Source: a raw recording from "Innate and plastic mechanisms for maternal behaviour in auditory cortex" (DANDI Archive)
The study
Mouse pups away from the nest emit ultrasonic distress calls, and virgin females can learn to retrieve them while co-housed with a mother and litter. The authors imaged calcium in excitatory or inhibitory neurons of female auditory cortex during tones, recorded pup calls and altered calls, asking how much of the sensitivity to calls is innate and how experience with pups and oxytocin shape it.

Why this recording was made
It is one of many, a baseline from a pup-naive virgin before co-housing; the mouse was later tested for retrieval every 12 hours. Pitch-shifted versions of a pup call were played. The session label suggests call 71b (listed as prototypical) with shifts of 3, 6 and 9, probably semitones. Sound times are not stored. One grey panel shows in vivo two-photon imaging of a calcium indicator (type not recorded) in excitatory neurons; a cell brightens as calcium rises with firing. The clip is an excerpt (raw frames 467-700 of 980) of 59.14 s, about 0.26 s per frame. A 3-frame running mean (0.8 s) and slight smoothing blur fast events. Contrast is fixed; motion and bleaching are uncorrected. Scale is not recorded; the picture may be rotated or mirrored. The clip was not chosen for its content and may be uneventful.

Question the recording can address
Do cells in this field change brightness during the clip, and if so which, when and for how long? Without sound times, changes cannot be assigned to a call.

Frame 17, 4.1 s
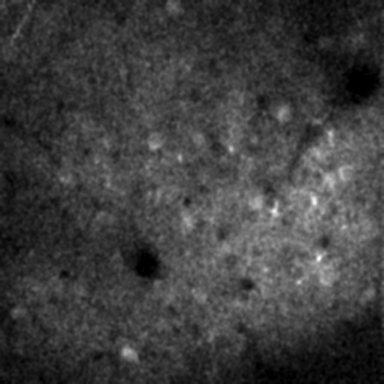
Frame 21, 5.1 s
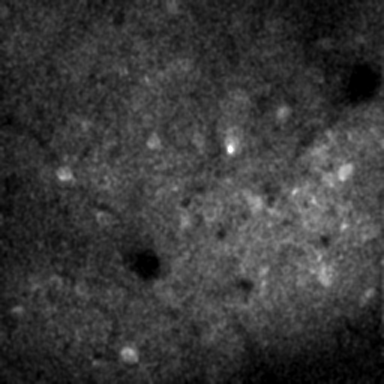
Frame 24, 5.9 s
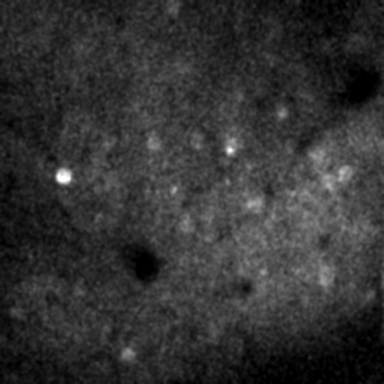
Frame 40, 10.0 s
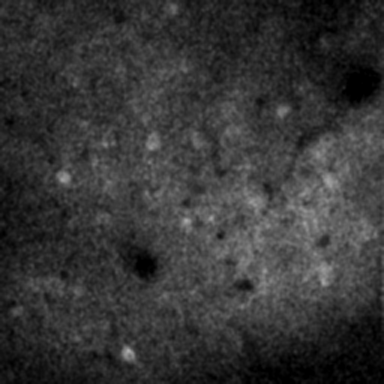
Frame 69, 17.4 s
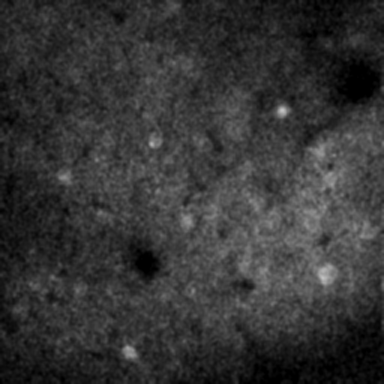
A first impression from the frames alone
Several elements repeat at about 30.7 s, as a repeating three-sound series would produce. Seen: the two neuropil rises peak near 4.4 and 35.1 s. The ring-outlined neuron follows each by about half a second (4.9 and 35.6 s). The ring-shaped neuron shows its first clear ring near 24.8 s and again near 55.3 s. The neuropil and the ring-shaped neuron therefore share an interval of about 30.5 to 30.7 s but occupy different slots of a 10.2 s rhythm. From the background: the label suggests three shifts (3, 6, 9). Inference: if three sounds are cycled in fixed order every 10.2 s, the neuropil favours one and the ring-shaped neuron another, which would be call-variant selectivity before any pup experience. Each pair is only two events, the ring-outlined neuron also rose off this pattern near 30.5 s, and many cells do not follow it, so chance remains possible.

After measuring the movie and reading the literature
Hidden sound clock; possible repeating three-sound order
Brain tissue in a pup-naive mouse brightens at moments that fit a 10-second clock seen in two other mice hearing pitch-shifted pup calls, and in this mouse and one of those two the cells that repeat mostly do so on every third beat, which hints at three sounds in fixed order but rests on two presentations of each.

The decisive tests, the authors' stimulus log and the remaining 746 raw frames, could not be run. Two tests that could be run came out against a simple reading: the main movie's clock is not significant once its two strongest slots are removed (p=0.12-0.17), and NV32 units show no every-third pattern (3 of 21).

What is seen: in this pup-naive virgin, auditory-cortex neuropil brightens strongly near 4.4 and 35.1 s, 120 raw frames apart. A ring-shaped neuron fires near 25 and 55 s and not in the other four slots (z = 45 and 14). These parts of the observation stand. The ring-outlined neuron does not: its second response is weak and it rises off the pattern. 'Whole-field' is too broad, since only right-hand neuropil clearly favours the two times.

Two other mice hearing pitch-shifted calls, NV32 and NV115, show neuropil rises in 6 of 6 slots of 40 raw frames (10.24 s), at the phase where this movie's rises fall. Three movies with other sounds show no detectable clock. Sound is the best explanation of the clock, but that is inferred. The three-frame running mean blurs onsets by about one frame and cannot make a 40-frame period. The excerpts start at different raw frames (467, 275, 175), so cutting cannot align them. The excerpt does limit this movie to six slots.

Is the order a fixed cycle of three? The main movie suggested it: 9 of 10 multi-slot units repeat every third slot, but 8 belong to one co-active ensemble. The independent support is NV115, where 9 of 11 multi-slot units repeat every third slot and all three predicted pairs occur; its map pairing ranks first of 15 in every variant. With six slots p cannot fall below 0.067. NV32 does not agree, so I claim the cycle only for this movie and NV115, at about 62 %. Whether any cell prefers a pitch is untested, because no slot can be assigned to a pitch, and with two trials each unreliable or state-dependent responses remain a real rival.

Sparse, stimulus-selective auditory neurons are known; the nearest paper opened, PMC11538960, shows them for vocal syllables in young mice. The source abstract already reports naive tuning to call tempo. What is left as new is a single adult naive case with pitch-shifted pup calls, and a way to estimate the missing sound times. The source paper could not be opened, so even that may be in print.

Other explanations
1. Same clock, pseudorandom order, with slots 1/4 and 3/6 agreeing by chance (about 22 %). For: six trials only; NV32 has no every-third structure (3 of 21); random order is used in related studies. Against: NV115, 9 of 11 units in all three predicted pairs.

2. All slots equally effective, but unreliable or state-dependent responses (about 15 %). For: NV32 responds in every slot with mixed patterns; the ring-shaped neuron's two responses differ 3.4-fold; the slot-1/4 units could be one network state occurring twice. Against: large z in chosen slots with near-zero elsewhere, and NV115 units that skip slots 1 and 4.

3. Spontaneous network events 30.7 s apart by chance (about 10 % for the main movie). For: many off-clock events; clock not significant without slots 1 and 4. Against: both rises and both ring-neuron events fall near the phase found in two other mice.

4. Acquisition artefact every 40 frames, such as concatenated sweeps with a brightness step, or motion, focus or gain (about 2 %). Against: no detectable 40-frame rise in three movies of the same dataset, uneven rises across the field, single cells selective, small shifts. Vessel pixels sit at the display floor and give no gain check.

Percentages overlap because 1 and 2 keep the clock.

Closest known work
Nearest paper opened: PMC11538960 (passages read). Two-photon imaging of layer 2/3 auditory cortex; cells mostly respond to one of five tones or syllables, in young mice. Same: sparse, stimulus-selective cells. Differs: age, adult-male syllables, random order, 5 s interval. Left as new here: only a pup-naive adult female case with pitch-shifted pup calls, and recovery of likely sound times from the fluorescence.

PMC7677212 (source; not openable, abstract read in the record): same dataset and naive state, tuning to tempo rather than pitch.

PMC7275866 (passages read): single-unit tuning to frequency trajectories of vocalisations in naive and maternal females, randomly interleaved. Differs: electrophysiology, frequency modulation instead of whole-call pitch shift.

PMC5830453 (passages read): neurons tagged by sound exposure in naive mice and mothers; sparse, heterogeneous responses. Differs: anaesthetised patch recordings, no pitch shifting in the passages read.

PMC8387235 (passages read): co-housing study with single units and photometry; pseudorandom tones at 0.5-1 Hz.

PMC2214813 and PMC4073926 (not opened; search abstracts only): sound coding across neurons in unanaesthetised auditory cortex; selective vocalisation responses in rat.

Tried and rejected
- Clock in the main movie without slots 1 and 4: not significant (p=0.12-0.17).
- Cycle test on NV32 units: negative (3 of 21, p=0.73). Its map pairing ranks 1-5, but rank 2 also occurs in clockless NV63, so it is not support.
- All-event phase test in the main movie (R=0.32, p=0.004) treats co-active elements as independent; not relied on.
- Main-movie lag-3 map correlation (0.46 for slots 1-4, others at most 0.27): circular and driven by one ensemble. Without the most variable 15 % of pixels it is 0.17 against at most 0.04.
- Main-movie unit permutation also gives p=0.067, but is circular.
- Off-clock control for the pairing rank: NV115 ranks 2-13, but one main-movie phase (12) also ranks first.
- Same mouse hearing other calls (NV37_951): no clock, no multi-slot pattern; five slots cannot test a six-sound cycle.
- Vessel gain check: clipped.
- Deep neuron steps up in slots 1-5, z at most 3.2: suggestive only.
- Predicted rises at raw 125, 245, 365, 725, 845, 965: not testable; only raw 467-700 supplied.

